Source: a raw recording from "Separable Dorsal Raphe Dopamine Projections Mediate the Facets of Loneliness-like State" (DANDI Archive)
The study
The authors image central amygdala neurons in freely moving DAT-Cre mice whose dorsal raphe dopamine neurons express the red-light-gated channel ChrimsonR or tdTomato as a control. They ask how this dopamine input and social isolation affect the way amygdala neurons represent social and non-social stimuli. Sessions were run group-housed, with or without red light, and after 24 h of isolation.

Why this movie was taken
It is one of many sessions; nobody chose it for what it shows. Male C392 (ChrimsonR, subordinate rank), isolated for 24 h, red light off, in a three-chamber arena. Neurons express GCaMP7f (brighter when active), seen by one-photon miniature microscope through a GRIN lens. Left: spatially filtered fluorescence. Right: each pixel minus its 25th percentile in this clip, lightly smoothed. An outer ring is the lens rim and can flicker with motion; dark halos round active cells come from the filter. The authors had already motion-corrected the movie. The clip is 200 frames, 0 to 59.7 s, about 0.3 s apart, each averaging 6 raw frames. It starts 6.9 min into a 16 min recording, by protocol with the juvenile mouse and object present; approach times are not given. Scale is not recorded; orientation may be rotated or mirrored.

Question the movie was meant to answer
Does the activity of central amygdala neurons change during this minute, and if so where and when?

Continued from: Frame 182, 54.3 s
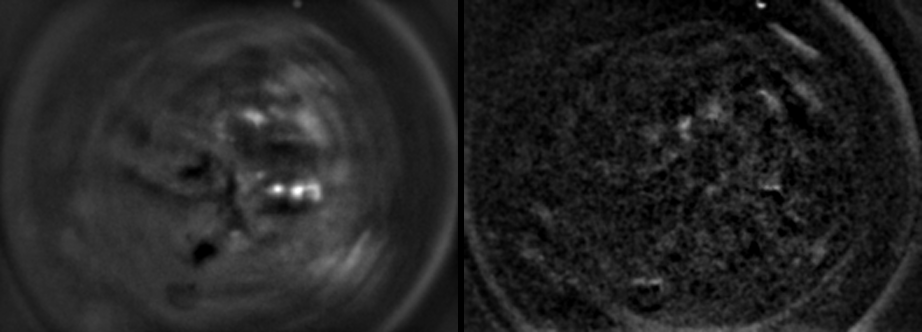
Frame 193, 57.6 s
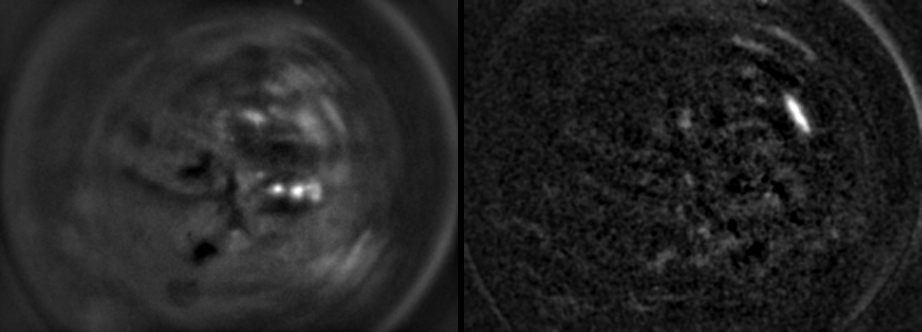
A neuron at the lens margin switches on abruptly while most sources active at 54.3 s wind down. Its GCaMP7f streak is absent at 55.8 s, clear by 56.4 s and very bright at 57.0-57.6 s, a steep rise that fits strong, repeated spiking. The rim and lower-vessel patch look similar at 55.5 and 56.4 s, yet only the later moment shows the streak, so movement cannot readily explain it. Its position and shape match the streak that burst at 6.6 and 28.8 s, so it is probably the same neuron firing again, although lens blur could hide a close neighbour.

The long peripheral streak fades slowly, consistent with reduced firing and calcium clearance. The compact neuron nearer the vessels falls to about half its recent level but stays raised, while its neighbour weakens to a trace. A faint streak inward of the peripheral one appears at 56.7-57.0 s and persists, possibly a weak response in another cell.

The broad streak that appeared at 53.1 s fades gradually through 55.8 s and is gone by 57.0 s, a slow decay that fits calcium clearance in a blurred cell. The row's brief line of spots at 54.9 s again follows movement.

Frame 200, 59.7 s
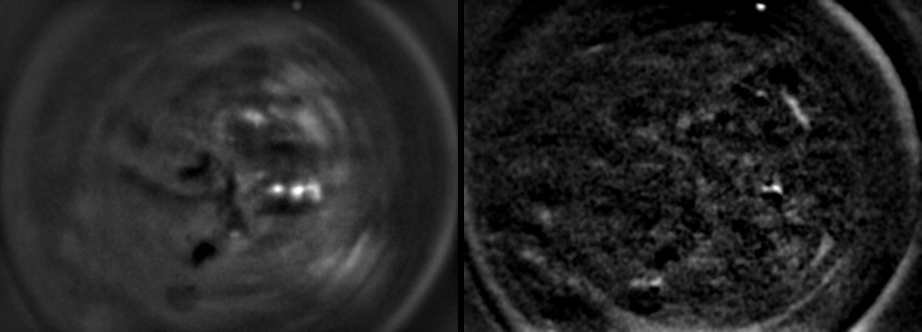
The active subset winds down as the clip ends, with no convincing recruitment. The neuron that switched on at 56.4 s keeps a bright GCaMP7f streak through 58.2 s, though already past its peak, then thins to about half its peak signal by 59.7 s. This fits a burst that has eased, with calcium now cleared faster than it enters. The fade begins before the large tissue shift at 59.7 s, which may exaggerate the last step.

The long peripheral source and its faint inward neighbour are nearly lost by 59.1 s, while the compact neuron nearer the vessels stays weakly raised. The row's flattened end-cell signal, the patch near the lower vessel and a streak at the margin on that side emerge from about 59.1 s as the rim moves, so none yet counts as firing.

Over this minute, small groups of neurons, mostly at the lens margin beyond the row, fired in staggered, partly overlapping bursts, and several of the same cells fired more than once. Whether these bursts followed social contact cannot be told here.

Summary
Central amygdala neurons are largely GABAergic, many inhibit their neighbours, and they help turn salient events into approach, avoidance and arousal. Spikes admit calcium, which brightens GCaMP7f quickly; clearance then dims it over seconds. Here small groups of neurons fired in staggered, partly overlapping bursts, several of them more than once. A marginal neuron was winding down at 0-4 s, with a brief response outside it at 2.4 s; a cell beyond the bright row burst at about 5 s, and two marginal cells followed from 5.7 to 9 s. The broadest recruitment came at 13-16 s, with sources on both sides of the row. A compact neuron, the row's inner cell and the cell beyond it were then active at 17-20 s. From 26 to 41 s two neighbouring marginal neurons fired in overlapping turns, with a brief burst across the row at about 36 s. A compact neuron nearer the vessels followed at 41-43 s, the margin again at 44-50 s, a more peripheral source at 52-54 s, and a last strong burst from about 56 s. The red light was off, so ChrimsonR was not driving these events.

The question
Yes, activity changes, and the movie answers this partly. When and where are clear for the strongest events: the marginal neurons (6.6, 27.3, 28.8, 33.3-34.8, 44.7, 48.0-49.2 and 57.0 s), the cell beyond the row (5.4, 14.7 and 19.8 s), the lower-vessel-side cluster (15.9 s) and the compact neurons (16.8-21.6 and 42.6 s). Nearly all lie on the row's side of the vessels; most other tissue shows no resolvable activity. Weaker changes are uncertain because movement alters the row's shape and the lower-vessel patch, as at 34.8 and 59.7 s. Marginal cells are blurred, so their number is unsure. The clip lacks behaviour times, so it cannot link activity to the juvenile, object, isolation or dopamine.

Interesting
1. Two neighbouring marginal neurons led in turn: one at 27.3 s, the next at 29 s, then the first again by 33-34 s. They overlapped, however: each began to rise while the other was still at half its peak or more, and both were bright at 9 s. Separate inputs are therefore the simpler reading. In slices of the lateral central amygdala about 29% of pairs are connected, one cell can halt another's firing, and most connections run one way (PMC5364643), so inhibition is possible but not shown. I am fairly sure of the order, not of the cause. Test: extract demixed traces, compare against shuffled timing over the full session, and record connected pairs in slices.

2. The same few neurons are reused. One marginal streak, already fading at 0 s, bursts from about 5.7, 28 and 56 s in the same place and shape; the cell beyond the row fires at 5.4, 14.7 and 19.8 s. This could mark cells tuned to a recurring behaviour or cells that are simply more excitable. Confidence is high that the places recur, moderate that each is one cell, given lens blur. Test: track cells across the session and align bursts to video.

3. The bright row is only modestly active here. Its inner cell bursts at about 18.5 s, and its end cell stays raised until about 16 s, then dims for good while the middle stays level, as if sustained firing tapered off. In two group-housed clips of this mouse, what looks like the same row brightens much more, by roughly 20-50%, so these cells are unlikely to be unhealthy. Differences in behaviour, isolation, light or focus could explain the contrast between sessions. Confidence is moderate for the changes, low on cause. Test: register the sessions and compare motion-controlled traces over their full length.

